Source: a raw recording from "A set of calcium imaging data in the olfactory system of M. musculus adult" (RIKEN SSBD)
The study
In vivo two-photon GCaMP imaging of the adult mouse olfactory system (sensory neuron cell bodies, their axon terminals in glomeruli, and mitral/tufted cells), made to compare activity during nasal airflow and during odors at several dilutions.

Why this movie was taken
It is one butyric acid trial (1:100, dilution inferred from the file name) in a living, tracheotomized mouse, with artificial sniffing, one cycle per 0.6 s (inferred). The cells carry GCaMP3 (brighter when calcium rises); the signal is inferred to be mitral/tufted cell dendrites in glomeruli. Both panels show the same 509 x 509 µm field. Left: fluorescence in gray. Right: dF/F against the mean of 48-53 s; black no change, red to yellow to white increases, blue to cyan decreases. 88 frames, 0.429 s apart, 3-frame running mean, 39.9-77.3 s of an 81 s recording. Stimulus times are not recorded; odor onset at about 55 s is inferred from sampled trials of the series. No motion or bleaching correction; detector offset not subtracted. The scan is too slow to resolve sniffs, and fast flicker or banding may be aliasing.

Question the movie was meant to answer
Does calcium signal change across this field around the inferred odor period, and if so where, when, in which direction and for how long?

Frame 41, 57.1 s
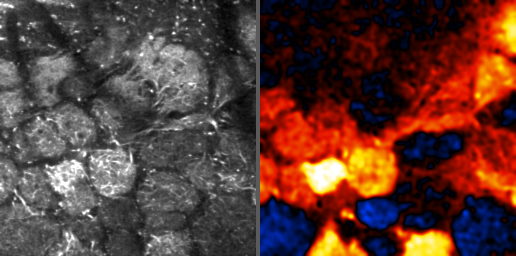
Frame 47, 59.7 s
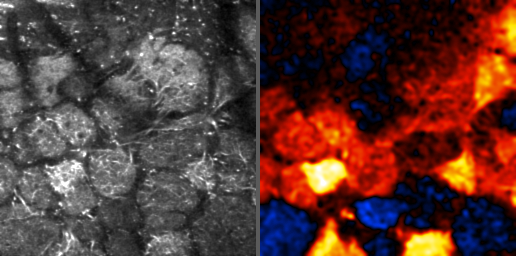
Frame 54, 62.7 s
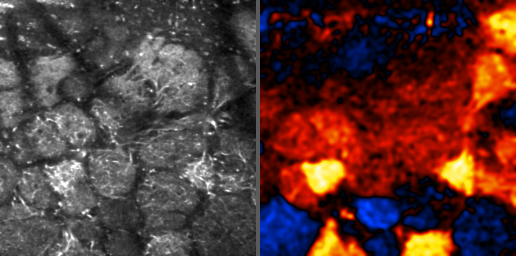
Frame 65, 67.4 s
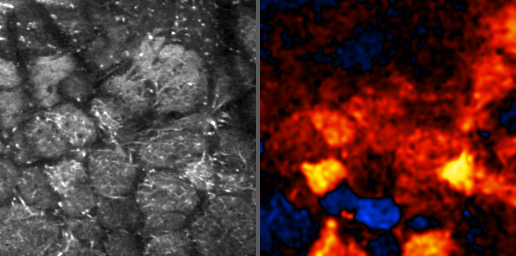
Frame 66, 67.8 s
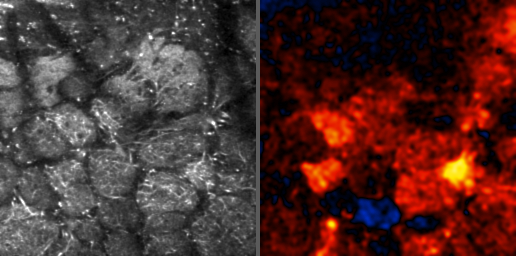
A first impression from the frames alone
The wedge-shaped tuft is late at both ends, as if it received a delayed copy of the odor drive. Seen: this tuft starts just after 57.1 s, over two seconds after the first responders, levels off by about 63.5 s, and still holds most of its calcium at 68.3-68.7 s when the compact and field-edge glomeruli have collapsed; it then drops steeply by 69.6 s. The onset and offset lags look similar. Inference: a similar lag at both ends fits slow odor arrival at, and clearance from, the epithelial zone feeding this glomerulus (butyric acid is very water soluble) at least as well as circuit release from inhibition. A low-affinity receptor alone should be late on but early off, which argues against the simplest weak-receptor explanation in my notes.

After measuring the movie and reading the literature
Late-brightening glomerulus is not a simple delayed copy
In three of three trials one glomerulus lights up about 3 to 4 seconds after its neighbours but goes dark only 1 to 2 seconds after them, and in two of the three it gives a brief first response together with the others, so a simple delayed copy of the odor does not fit; the cause is untested.

Butyric acid makes most responding glomeruli in this field brighten within a second of about 55 s and collapse at about 67.5 s. A wedge-shaped glomerulus at the right does neither. In three of three trials it reaches half its plateau 3.2-3.9 s after the bottom-edge glomeruli and falls to half 1.3-2.0 s after them. Drift is sub-pixel, saturation is minor, and on-time glomeruli in the same frames rule out a frame or indicator limit. 'Late at both ends' is real.

A simple 'delayed copy' is not supported. The half-height lags differ about two-fold in all three trials, with or without equal smoothing, though at a quarter of plateau they are close in two. The wedge climbs for about 5 s where early glomeruli take about 1 s, and a shifted early trace fits poorly (R2 0.71-0.77).

The wedge is also not silent at first. The three-frame running mean can be inverted almost exactly. In the recovered first odor frames the wedge rises 41, 64 and 32%, then falls to 14, 2 and 11% while its bright neighbour stays on. After removing worst-case light from that neighbour, 18, 47 and 12% remain (8.0, 8.6 and 3.3 SD). Among plateau-quiet placebo tiles, none of 56 drops as much in main or in trial 4, but 15 of 48 do in trial 5. The transient therefore stands in two of three trials. Small early brightening also occurs in two other glomeruli. Sniff aliasing could alter its size.

In three of three trials two neighbours show late onset and late offset apart: the oval above comes on at 61-63 s but goes off on time, and a left patch comes on nearly on time but goes off about 4 s late. Both in one glomerulus need not mean one transport lag.

The cause is untested: axon imaging, dilutions, flow rates and drug block were not available. I favour on-time drive, initially weak or held down, then recruited over sniffs (about 55%). Sensory-neuron dynamics alone are a serious rival (about 25%); slow odor arrival is less likely (about 15%) but not excluded. All claims concern one glomerulus in one field.

The source paper was not found in the open collection; Figure S4A-S4B, named in the file, may show these trials. Slow facilitating rises and prolonged tails in single glomeruli, including to another carboxylic acid, are already described (PMC8059884). What is left as new is only their combination here.

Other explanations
1. Slow odor arrival and clearance at one epithelial zone (the reader's reading) as the main cause: about 15%. For: late at both ends 3 of 3; 25%-level lags close in 2 of 3. Against: transient in 2 of 3; half-height onset lag about twice the offset lag or more in 3 of 3; ramp, not shift. Slow absorption with unequal loading and clearance, plus a transient from another structure, is not excluded.
2. Sensory-neuron dynamics alone (facilitating or low-affinity receptors with slow deactivation): about 25%. For: slow facilitating and prolonged glutamate input is published (PMC8059884). Against: a plain sensory ramp does not give a transient then a dip. Untestable here.
3. Light from the right neighbour: under 5% for the ramp (158% inside, about 47-68% beyond the edge, trial 5). For the transient it fails in main and trial 4 on the worst-case test, and is possible in trial 5 (about 40%).
4. Motion, bleaching, running mean or aliasing: under 5% for the lags. Sniff aliasing does explain the ripple and probably the shoulder at 68.3-69.1 s, and could change the size of the one-to-two-frame transient.

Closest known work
Nearest opened: PMC8059884 (Moran et al. 2021; passages read). Glutamate and calcium on mitral/tufted dendrites in mouse glomeruli show onset transients, prolonged increases that return slowly after odor offset, and slow 'facilitating' rises, e.g. to hexanoic acid; patterns differ between glomeruli for one odor. Same: slow ramp and slow return at glomerular level. Left as new: only the combination in one glomerulus (brief transient, dip, roughly 5 s ramp, 1-2 s overhang) during a roughly 12 s butyric acid stimulus; I did not find it in the passages read.
PMC8578712 (passages read): blocking multisynaptic excitation changes slow patterns modestly, favouring sensory drive; no multi-second delay in the passages read.
PMC6768483 (passages read): response timing differs by bulb region, discussed with airflow and sorption; regional rather than one glomerulus among on-time neighbours.
PMC3610170 (passages read): anesthetized glomerular responses follow respiration; no matching late glomerulus in the passages read.
PMC3761593 (odor afterimage): tried, not in the open collection.

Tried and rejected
Pure delay of the early trace (R2 0.71-0.77) and delay plus one low-pass constant (0.83-0.89) fit worse than unequal rise and fall constants (0.90-0.97), which has one more parameter. An OFF rebound in the wedge was considered because the oval below and the top glomerulus rebound at 68-70 s; unproven, since the shoulder falls on the sniff-alias ripple. First-crossing half-rise on unaveraged traces was dropped because the transient trips it (trial 4: 55.75 s). My first report leaned on the transient in three trials; the placebo tiles cut this to two.

